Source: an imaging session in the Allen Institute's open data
# A familiar picture is signalled twice, and drinking turns both signals down

In this mouse's visual cortex, the response to a picture is only half over when the picture disappears. One set of excitatory cells fires while it is on the screen. A second set, nearly as large and also selective for particular pictures, fires in the grey gap that follows. In the upper-layer patch of primary visual cortex imaged here, the second set is the majority.

Both sets respond strongly to pictures the animal has known for 38 sessions, and, judged by their fluorescence, repeating a picture does little to tire them. Their responses do fall by half just after the picture changes, which looks like adaptation. But that fall happens when the mouse stops to drink its reward, and it is over within about four seconds.

## The circuit and the experiment

Primary visual cortex (V1) receives the eye's signals through the thalamus and exchanges them with its neighbour, the lateromedial area (LM). In both areas, excitatory cells of layer 2/3 mainly supply other parts of cortex, while layer 5 also sends output to structures below the cortex.

The Allen Institute imaged 394 excitatory cells at once, about 11 times a second, in a 173-day-old male mouse that was head-fixed but free to run. The cells made GCaMP6f, a protein that brightens with the calcium that enters during firing. The upper cells lay 181 µm down, in layer 2/3: 154 in V1 and 132 in LM. The deep cells lay at 371 and 379 µm, probably near the top of layer 5: 58 in V1 and 50 in LM.

For an hour, one of eight photographs flashed for 0.25 s, followed by 0.5 s of grey. The picture repeated until it changed, and a prompt lick after a change earned water. About one flash in twenty was left out. Five minutes of grey came before and after the task, and a 30 s film, shown ten times, ended the session.

This mouse divided the hour in two. For 40 minutes it ran three quarters of the time and caught 124 of 185 changes. It licked on none of 26 sham changes, though it often licked too early. Then it quit, sat mostly still, and caught 3 of the remaining 107. The same cells therefore saw the same pictures while the animal was running, drinking and idle.

All measurements below come from this one session. Ranges in brackets are 95% intervals across trials.

## 1. Half of the tuned cells fire after the picture has gone

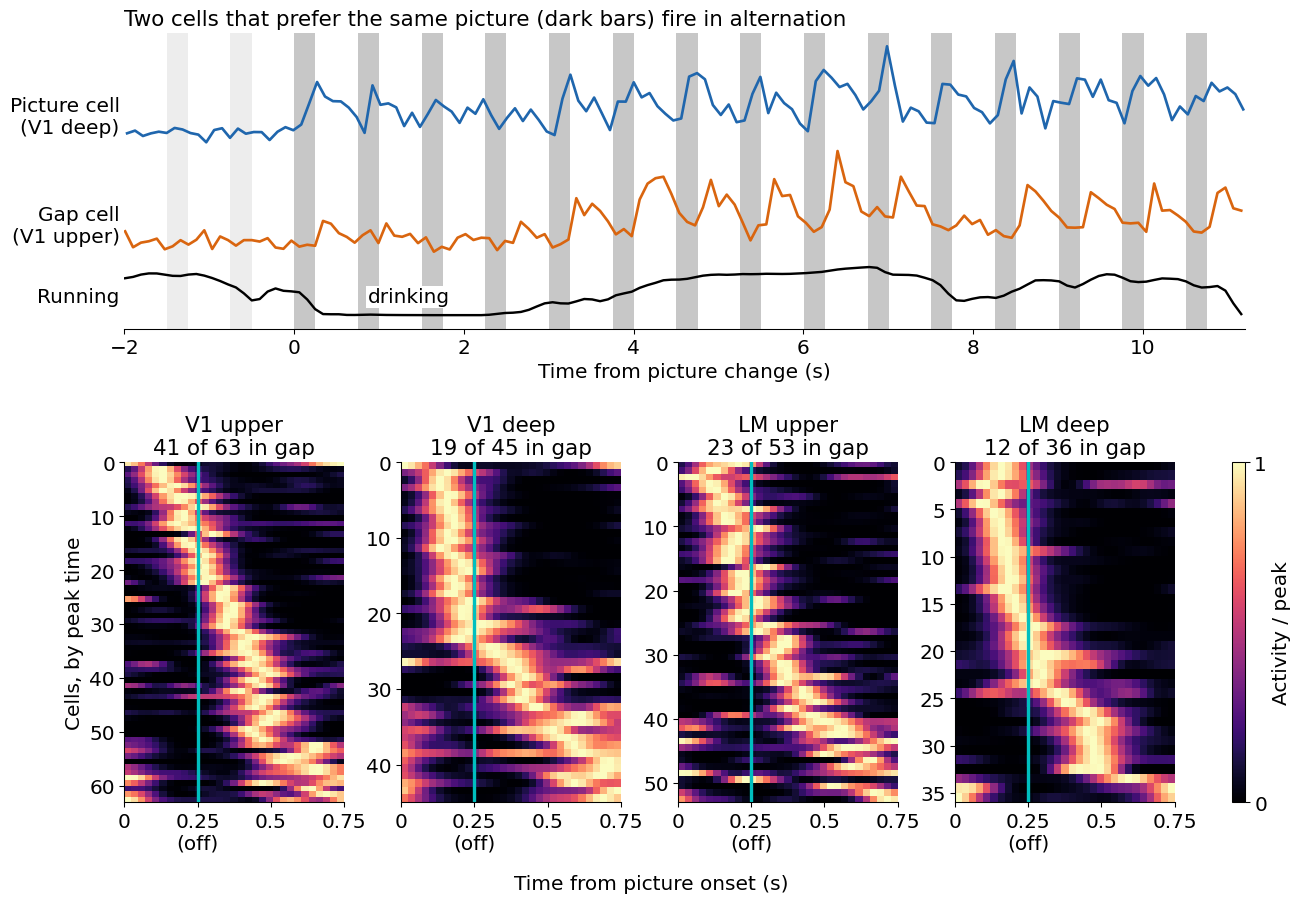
Half of the cells, 197, had a picture preference that exceeded chance and repeated across trials. These tuned cells made up 41% of the upper cells and 75% of the deep ones, although quiet cells are easier to overlook at depth. Two thirds of them responded to just one picture, in the sense that no other evoked half as much.

Of the tuned cells, 102 were "picture cells", typically peaking 0.19 s after the picture appeared. The other 95 were "gap cells", typically peaking about 0.2 s after it vanished. The top of the figure shows one of each taking turns. Below, cells ordered on half of the trials keep their timing in the other half. Their peaks cover the whole cycle, so the two sets divide a continuum.

Gap cells made up 65% of the tuned cells in upper V1, against 42% in deep V1, 43% in upper LM and 33% in deep LM. Their signal is new activity and cannot be the fading glow of an earlier response. The typical gap cell stayed near its resting rate during its preferred picture, then rose to about seven times that rate. Most kept this timing whether the mouse ran or sat.

The population identified which of the eight pictures had been shown on 74% of held-out flashes while it was on, and on 63% early in the gap. It still reached 42% late in the gap, where chance is 12.5%. Upper V1 alone was as informative about a picture that had just gone (48%) as about one that was present (46%).

Late responses that preserve a stimulus's identity are known from layer 2/3 of mouse V1, though after much briefer flashes of gratings (Funayama and colleagues, PLoS Biology, 2015). The simplest explanation here is that a picture's disappearance is itself a visual event. Each dark patch brightens back to grey and each bright patch dims, driving a different set of receptive fields. Rebound from inhibition could contribute, and local recurrent excitation might sustain the latest cells. A single flash duration cannot separate these possibilities.

## 2. Picture cells seem to adapt little, and gap cells start slowly

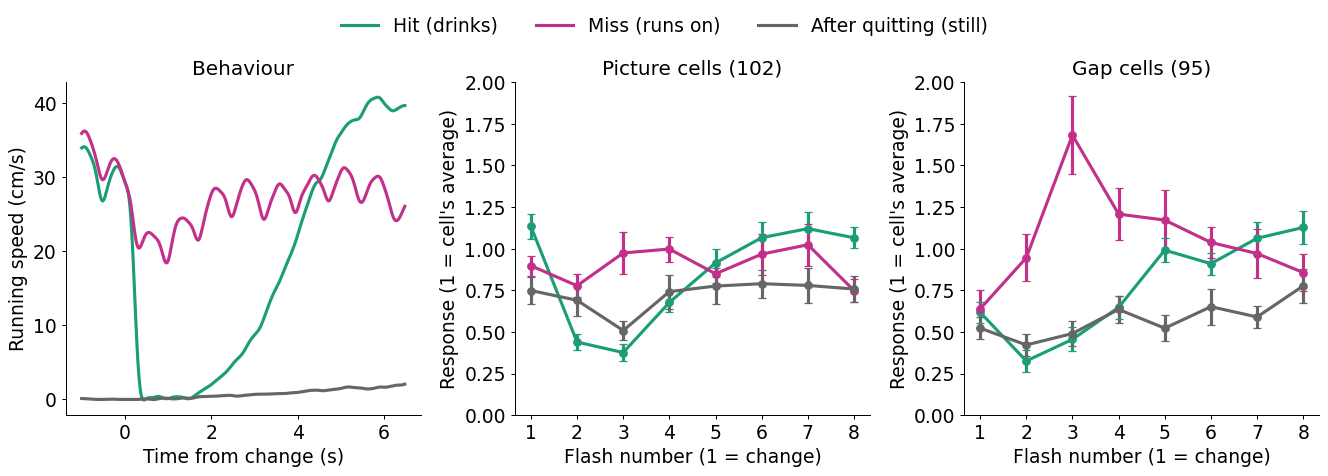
An influential account of this task holds that synapses weaken with repetition, so that a changed picture stands out by evoking a larger response (Hu and colleagues, PLoS Computational Biology, 2021). The picture cells here gave it limited support. Their response to the first flash averaged 1.00 times (0.91–1.09) their response from the sixth flash onward, once calcium left over from earlier flashes is allowed for.

That average hides consistent differences between cells: 13 picture cells weakened significantly with repetition and 15 strengthened. Deep LM showed the clearest preference for the first flash, 1.29 times while the mouse worked. Cells picked for responding to first flashes gave ratios of 1.2 to 1.5 on other trials. Picture cells also responded 1.36 times (1.14–1.61) more strongly after a skipped flash, as if recovering from a brief depression.

The amount of adaptation depends on the measure. The archive's detected calcium events, an estimate of firing, put the first flash at 2.1 times the later ones: about 3 times while the mouse worked, and little above 1 once it was idle. They appear to undercount sustained responses, since plainly visible transients late in a run of flashes often go undetected. The fluorescence itself points to mild adaptation.

Gap cells went the other way. Their first response was 0.68 (0.59–0.77) of their later ones; 25 grew significantly and 2 shrank. On hits, however, that first response coincides with stopping and licking. After unrewarded changes the ratio was still 0.7 in fluorescence, but about 0.9 in detected events, too close to 1 to show lasting growth. Both measures agree on a brief build-up: after a miss, the response rose two- to threefold by the third flash, then fell back.

Depression at input synapses could explain the cells that weaken. Inhibition that fades with repetition is a plausible guess for those that grow, although the indicator may exaggerate growth as calcium accumulates.

## 3. The visual response halves while the mouse drinks

The large dip in the figure above belongs to rewarded trials. After a hit, responses to the second through fourth flashes fell to 0.46 (0.41–0.52) of their later level. The fall occurred in 174 of the 197 tuned cells, in both areas and at both depths. It lifted by the fifth or sixth flash, as the mouse resumed running.

After a miss, the same flashes evoked 1.09 times (0.95–1.21) the later response. In the idle mouse they evoked 0.83. The screen showed the same kind of sequence in each case, so repetition explains at most a small part of the dip.

Stopping does not fully explain it either. Responses during rewarded stops were 0.40 times (0.33–0.49) those during unrewarded stops of similar length. The eye stayed open and gaze barely moved. Untuned cells did not dim, which argues against the tissue moving out of focus. Rewarded stops did involve more licking and came earlier in a run of flashes, so the water itself is not isolated as the cause.

Consumption seems to put the cortex briefly into a state of low gain, meaning less output for the same picture. Long idleness did nearly as much: responses while drinking were 0.7 to 0.9 of those after the mouse had quit and sat still. A pause in arousing input, or active inhibition linked to licking, could cause the dip. Which one operates is a guess.

The moment before the drink was different. Picture cells responded 1.26 times (1.05–1.55) more strongly to a change that was caught than to the same picture when it was missed. This need not be a cause of detection, because the mouse was already braking. On hits it slowed from 31 to 4 cm/s within about a third of a second, well before its typical lick at 0.51 s. Even on misses it slowed to 21 cm/s, so some missed changes had evidently registered. Hit rates ranged from 22% to 96% across the eight pictures, with no evident relation to the size of the population response each evoked.

## 4. Running strengthens picture responses at both depths

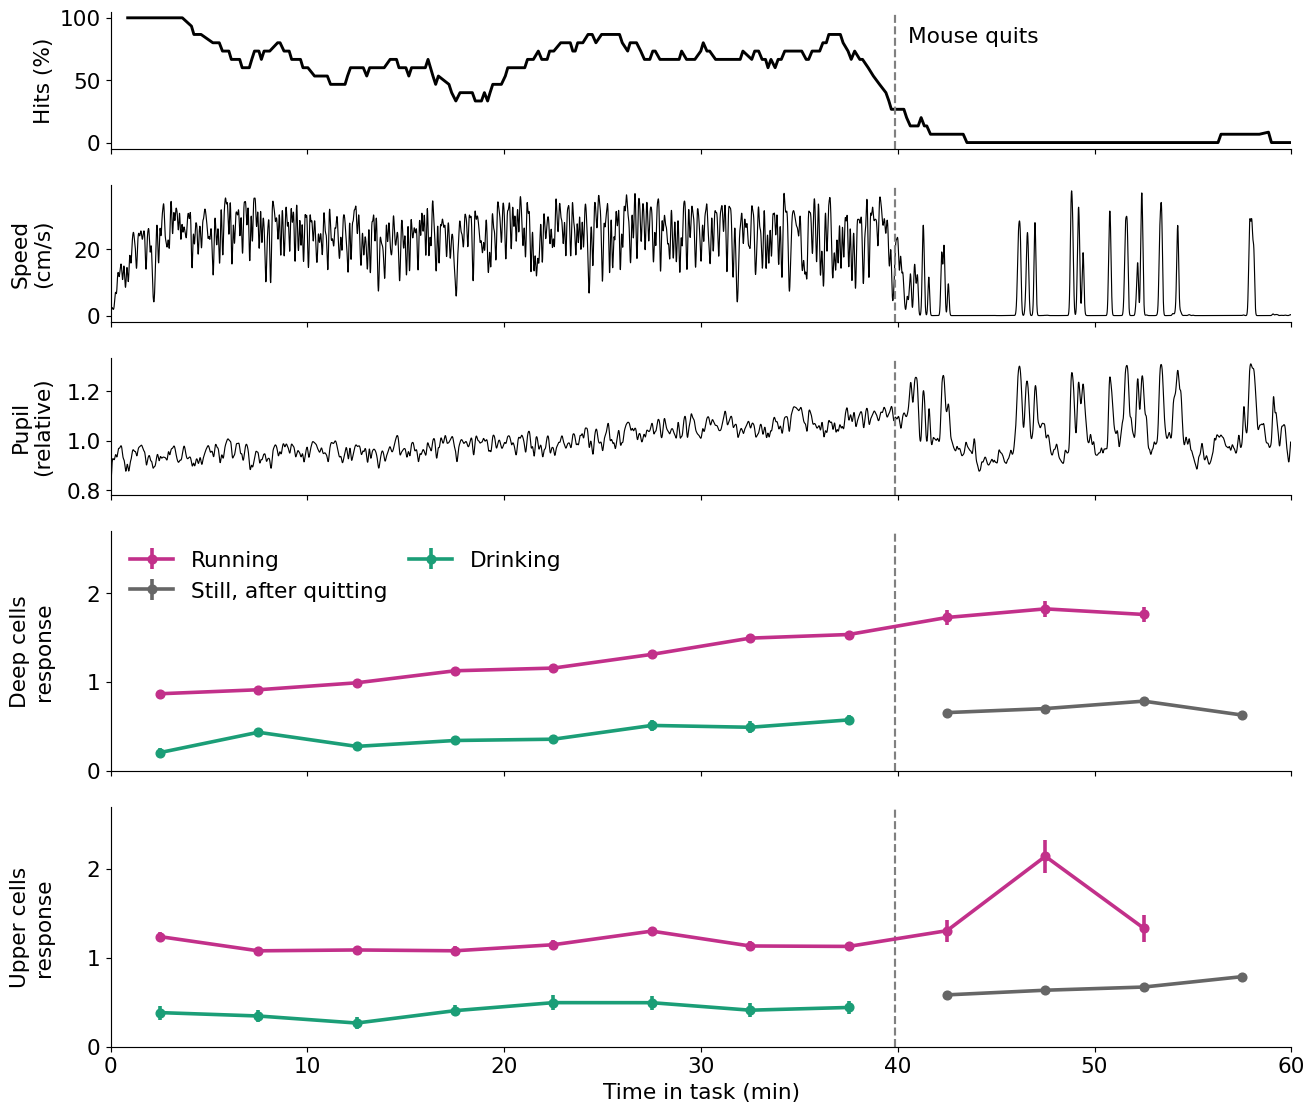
Responses to preferred pictures were about 1.7 times larger during running than during stillness in deep cells, and 1.9 times in upper cells, leaving drinking aside. Detected events gave 1.6 and 1.4, so neither depth clearly gained more. Most stillness came after quitting, when the eye was also narrower and the gaze had shifted.

The depths differed in how many cells running held down. During the task, 43 of 108 deep cells were significantly more active when the mouse ran, and 9 were less active. Upper cells split: 43 of 286 rose and 39 fell. Two thirds of those that fell were untuned cells, which were rarer in the deep fields. Cells tended to keep their direction of change before and after the mouse quit.

Running speed and pupil size together predicted 37% of the flash-to-flash variation in the deep population's response on held-out trials, and 9% in the upper population's. But the upper response was much noisier: of the variation that cells shared, speed and pupil predicted about half at both depths. Most of the pupil's contribution was a slow rise over the hour. Even in the motionless mouse, though, deep responses rose with the pupil (correlation 0.30).

After giving up, the mouse occasionally broke into short runs, with a pupil about a fifth wider than during working runs. Deep responses then reached 2.5 times, and upper responses 2.2 times, their size in the surrounding stillness. They exceeded even those of the last ten working minutes, by 1.3 and 1.8 times, although the deep responses were already climbing and the upper excess came mostly from one five-minute stretch. These bouts total under three minutes, but they show that strong responses do not require the animal to be performing.

Running is known to raise visual responses. One proposed route is through inhibitory VIP cells, which suppress other inhibitory cells, though recordings show that this cannot be the whole explanation (Pakan and colleagues, eLife, 2016). The pattern here would fit a shared arousal signal that amplifies cells the pictures drive, while stronger inhibition quietens some that they do not.

## 5. Deep responses appear to grow as the mouse works

Thousands of flashes left no visible fatigue. Between the first and last 13 minutes of work, deep responses during running grew 1.54-fold (1.41–1.66). They rose in 69 of 81 tuned cells, and about equally in V1 and LM. Upper responses stayed about level, at 1.04 (0.87–1.21). Running speed was about 33 cm/s in both periods.

The pupil widened by about 12% over the same time, so slowly rising arousal is a candidate. Two observations go against that reading. Within five-minute stretches of running, pupil size barely predicted deep responses. The imaged fields also drifted sideways by up to a cell's width, and deep V1 cells became brighter relative to their surroundings, as they would if they were coming into focus. Deep LM brightened much less, but there the cells that brightened most also grew most (correlation 0.5). The growth could therefore be partly or largely optical.

## 6. A missing picture is not replayed

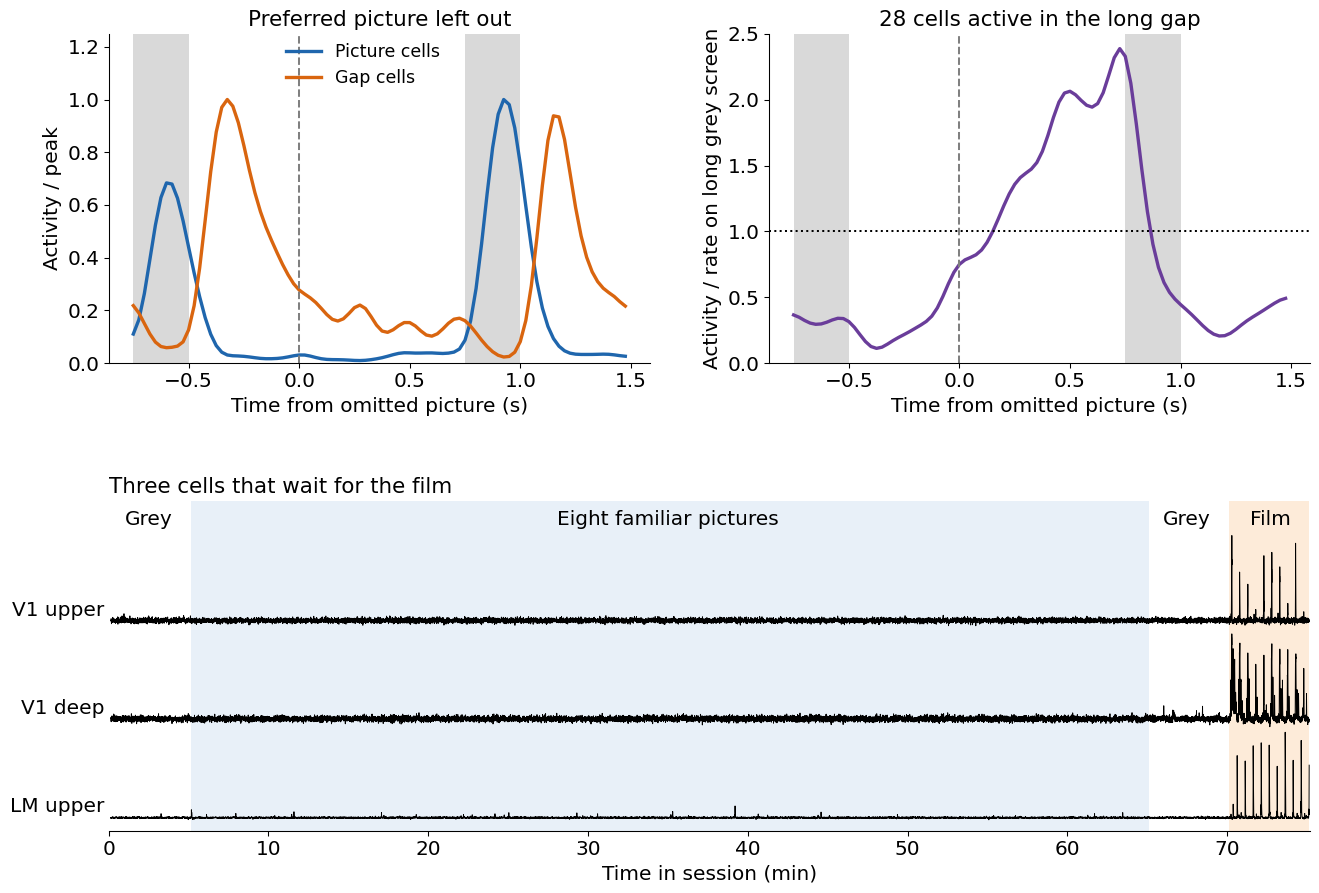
When their preferred picture was left out, picture cells stayed almost silent, at about 6% of their usual response. Gap cells trailed off from the previous flash and produced no new peak. The pattern that had identified the picture in the gap faded to 19% accuracy about 0.7 s after the last picture ended, and to chance by about 1.1 s. It lasts long enough for the ordinary gap and little longer. Even after 38 sessions, these cells showed no sign of filling in the expected picture.

Total activity during an omission was about a fifth lower than in a normal cycle. Against this background, 28 cells (7%), spread over all four fields, became more active, where chance would give about four. Their activity climbed through the lengthened gap until the next picture cut it off. On held-out trials such cells were about five times as active as in ordinary gaps, and they kept responding after the mouse quit.

These cells look like cells that pictures hold down. Of the 28, 24 were more active on the long grey screens than during the task, compared with 42% of other cells. Their climb began before the missing picture was due. It did reach about twice their grey-screen rate, or 1.6 times on held-out trials, so simple recovery may not be the whole story.

VIP cells in this task are known to be suppressed by familiar pictures and to ramp up during omissions (Garrett and colleagues, eLife, 2020). In passively viewing mice, similar ramps have been traced to relaxation from the previous stimulus, with no need for prediction (Huang and colleagues, Science Advances, 2026). Release from inhibition, perhaps with a rebound, is the most economical reading here too.

## 7. The pictures redistribute activity, and the film adds to it

Averaged over all cells and the whole flash cycle, the task hardly raised activity above that on a blank screen. With the mouse still, the ratio was 0.96. Tuned cells rose to 1.4 times their grey-screen rate while the others fell to 0.54, a contrast somewhat sharpened by how the groups are defined.

The film raised the rate of detected events to 2.9 times the task level, and the fluorescence signal by a smaller factor of 1.5 to 2. Arousal probably contributed, since the pupil was wider. But the film still gave 2.5 times the event rate when only motionless periods are compared, and 1.8 times when only periods with a wide pupil are compared.

It also recruited cells that the task had left unused. In all, 181 cells followed the film reliably, including 96 of the 197 with no picture preference. Tuning to a task picture gave no advantage: 85 of the 197 tuned cells followed the film. In 48 cells, the average response to their best moment of the film exceeded anything they did in the entire hour of the task. The figure shows three striking examples, nearly flat for 70 minutes and then firing on almost every showing.

These quiet cells were evidently healthy and visual. They probably need a shape or movement that eight still pictures never supplied. Familiar pictures are also known to recruit fewer excitatory cells than novel ones (Garrett and colleagues, 2020), but this session cannot separate familiarity from the film's motion and variety.

## How far this reaches

Each combination of area and depth is one small field in one mouse. The abundance of gap cells in upper V1 could therefore reflect the part of each picture that this patch viewed, as well as its layer. Calcium signals miss isolated spikes and reveal little about inhibition.

A little screen light reached the detector, enough to mimic weak picture responses. Subtracting the surrounding tissue's glow in full cancels that light, and 94% of tuned cells then kept their identity as picture or gap cells. The fluorescence responses in findings 2 to 5 are free of it in the same way.

Within these limits, the session shows a division of labour. The picture selects which cells fire and at what point in the cycle, including the part when the screen is blank. The animal's state scales how strongly they fire, over a three- to fourfold range between drinking and an aroused run.

